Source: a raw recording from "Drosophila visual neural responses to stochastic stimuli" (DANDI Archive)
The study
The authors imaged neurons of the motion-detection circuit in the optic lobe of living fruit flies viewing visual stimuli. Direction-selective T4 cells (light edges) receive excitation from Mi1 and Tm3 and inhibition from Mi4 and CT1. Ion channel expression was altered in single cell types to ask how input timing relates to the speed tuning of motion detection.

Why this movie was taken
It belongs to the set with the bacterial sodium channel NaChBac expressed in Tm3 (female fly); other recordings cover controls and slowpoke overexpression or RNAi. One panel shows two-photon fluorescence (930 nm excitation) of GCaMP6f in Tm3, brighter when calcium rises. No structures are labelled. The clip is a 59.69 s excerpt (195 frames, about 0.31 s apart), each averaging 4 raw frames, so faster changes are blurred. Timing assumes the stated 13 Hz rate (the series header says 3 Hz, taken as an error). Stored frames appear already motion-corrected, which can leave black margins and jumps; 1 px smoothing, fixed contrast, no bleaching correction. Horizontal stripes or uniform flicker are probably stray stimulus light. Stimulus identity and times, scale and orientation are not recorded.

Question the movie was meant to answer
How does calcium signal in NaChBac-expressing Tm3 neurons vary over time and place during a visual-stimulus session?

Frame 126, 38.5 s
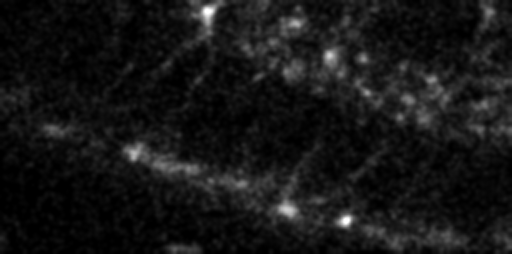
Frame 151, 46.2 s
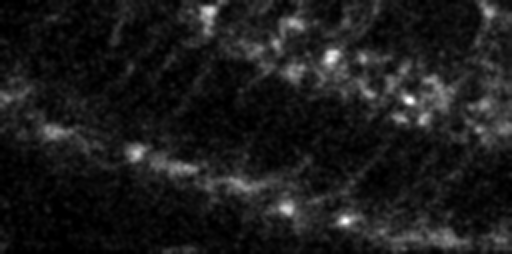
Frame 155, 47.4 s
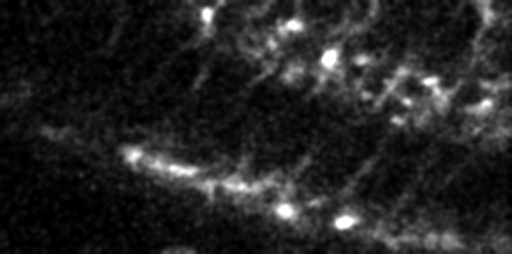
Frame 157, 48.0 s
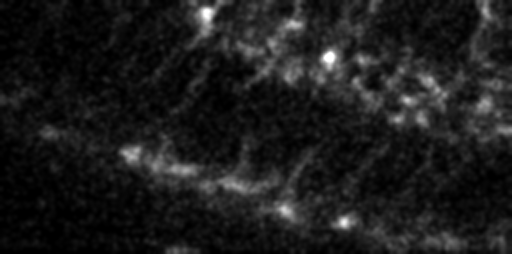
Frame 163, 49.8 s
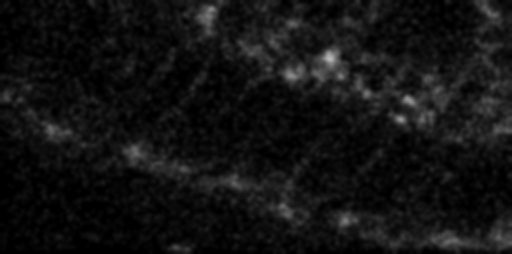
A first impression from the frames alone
One end of the thinner layer loses calcium just as the centre reaches its largest peak, once in every cycle. Seen: the end is bright at 46.2 s and nearly silent at 47.4 s while the centre is intense. The same reversal is seen between 15.4 and 16.9 s, 25.5 and 27.1 s, 35.7 and 36.9 s, and 56.0 and 57.8 s, and is noted before the 7.1 s peak. Both parts brighten together early in each bout. Established: Tm3 cells have local receptive fields and respond to brightness increases. Inference: the last event of each cycle has opposite sign in different columns. These columns may view a screen edge or another part of the pattern, or may receive surround inhibition when the central columns are driven. A stimulus-locked axial tilt of the tissue is the main alternative.

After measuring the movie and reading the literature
Most Tm3 columns burst as others switch off
In two of three flies whose Tm3 neurons carry an added bacterial sodium channel, many imaged columns burst with calcium in every 10-second cycle just as columns at one edge switch off, probably when the visual stimulus stops; of three flies without that channel, one shows a much weaker version and two show essentially none.

What is missing comes first. There is no stimulus log, receptive-field map, voltage signal or measure of channel expression, so the words 'stimulus offset' and any mechanism below are inference. Only three NaChBac flies and one fly of each other genotype were opened.

Tm3 neurons normally signal brightening and pass it to the T4 motion detectors. The first reader saw one end of the thinner Tm3 layer go quiet just as the centre reached its largest peak. That is real, in 6 of 6 cycles, more weakly in the first. Between frames 151 and 155 the end falls from 1.42 to 0.70 of its mean while the centre rises from 1.30 to 2.45. A scan over all phases, with no region chosen, finds 37.7% of bright pixels rising while 14.7% fall; re-registering each frame or omitting background subtraction changes little. Tilt is unlikely: the end keeps its pattern, and neurites outside the layer follow it. Averaging four raw frames blurs the order of events but cannot create opposite signs in one frame.

The explanation needs turning round. Control, slowpoke and slowpoke-RNAi flies are active for about 5 s and quiet for about 5 s. The end does the same, so its fall probably marks the stimulus ending and needs no inhibition from neighbours. The odd partner is the centre, whose largest event comes at that moment.

A second NaChBac fly repeats this: 61.4% of pixels rise as 18.6% fall, and the offset peak is the cycle's largest in 5 of 6 cycles (6 of 6 in the main fly). The third NaChBac fly barely responds and cannot be used. Without NaChBac the scan gives 3.7% up with 4.5% down, 10.7 with 3.2, and, in the slowpoke fly, 8.1 with 40.3. That last fly shows a weak version, so the event is not exclusive to NaChBac.

My leading explanation, at about 45%, is that NaChBac makes or enlarges an event at stimulus end. NaChBac commonly gives long plateau depolarisations. I tested whether the event is refractory, as a regenerative event might be; it was not supported (rho +0.54 and -0.14). The main rival is release from surround inhibition in columns viewing another part of the screen, regardless of genotype; an unlogged change of stimulus is also open.

The source paper could not be opened; its abstract mentions no offset bursts. The nearest paper opened, on NaChBac in Kenyon cells (PMC12487611), describes long depolarisations and reduced evoked calcium, but no offset event in the passages found. What would be new is the bounded offset event itself.

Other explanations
1. Surround inhibition of end columns by the driven centre (first reader), about 7% as the cause of the end's fall. Against: the same fall occurs in control, slowpoke and RNAi flies with no comparable neighbouring peak; the end falls to 0.94 even in cycle 1 when the centre event is small, and stays low after the centre decays. Not directly testable without receptive fields.
2. Release from surround or network inhibition at stimulus end in columns viewing a different part of the screen, independent of genotype, about 28%. For: sharp spatial split; slowpoke fly 861 has 8.1% of pixels up while 40.3% go down, a weak patch in its upper layer. Against: 37.7 and 61.4% in the NaChBac flies.
3. A different stimulus or a luminance step at its end in these sessions, about 15%. For: stimulus unrecorded, clips from different parts of the sessions. Against: same 10-s period and on-time.
4. Axial tilt or motion, about 3%. Against: small shifts, preserved pattern, neurites outside the layer, unchanged after re-registration, repetition in another fly. A red reference is missing.
5. Averaging, excerpting, display or stray light, about 2%. Averaging 4 raw frames blurs timing and could hide which side changes first, but cannot give opposite signs within one frame; the excerpt holds six cycles; uniform stray light has one sign, and the result is the same with and without background subtraction.

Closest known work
Nearest opened: PMC12487611 (at search words), NaChBac in Drosophila Kenyon cells. Same: long NaChBac depolarisations, cell-to-cell variability in current, reduced stimulus-evoked calcium influx. Differs: olfactory neurons; word searches for offset, rebound and after-odour returned no passage on a calcium event at stimulus end. Left as new: a spatially bounded offset calcium event in Tm3 of NaChBac flies, if the full recordings bear it out.
PMC13211874 (opened at search words): light flashes in Mi1, C2 and C3; calcium returns to baseline at light offset; feedback inhibition is suggested to build centre-surround. Differs: no NaChBac, no Tm3 offset peak in the passages read.
PMC6823504 (opened at search words): full-field binary stochastic flicker, about 13 Hz two-photon imaging of Mi1, about 10 min of stimulus. Same: stimulus family and frame rate. Differs: no 5-s epochs or offset event in the passages read.
PMC8371135 (opened at search words): surrounds in OFF-pathway inputs; nothing on this event in the passages read.
PMC6584069 (listing only): offset responses by post-inhibitory rebound in mouse auditory neurons; other species and cells, no NaChBac.
PMC5435463 (listing only): T4-input connectome, context only.

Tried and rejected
Against my reading: (a) a refractory event. Prior activity does not predict a smaller offset step: rho +0.54, p 0.27 (main) and -0.14, p 0.79 (891), six cycles each; I noticed one supporting cycle first and now drop the claim. (b) A rule choosing reference pixels by their own fall, with no location, locked in the main movie onto the later decay of the bursts and gave 0% rising (the script then stopped with an error before the other movies). So the 38.8% of a check depends on having chosen the end region as reference; the blind scan over all phases replaces it and gives 37.7%. That scan takes the best of 65 phases, so small values such as 3-12% are within what selection could give. (c) Slowpoke fly 861 shows a weak version. (d) NaChBac fly 914 is unresponsive. (e) In 891 within-epoch activity of burst and reference pixels is nearly uncorrelated (0.07; 0.71 in the main movie), but slowpoke 861 is also low (0.17), so this does not mark the genotype.
Also rejected: motion, tilt, saturation, background. A fixed-phase offset map was smeared. The detector of a check missed main cycle 1 and put cycle 6 at frame 185 rather than 187; frame-5 offsets in 861 and 883 lie at the clip start. Event width 0.6-1.9 s is for the main movie only; the automatic width failed in 891. Central regions in checks were drawn after seeing maps. All ten searches found nothing on NaChBac in Tm3 or offset events with NaChBac.

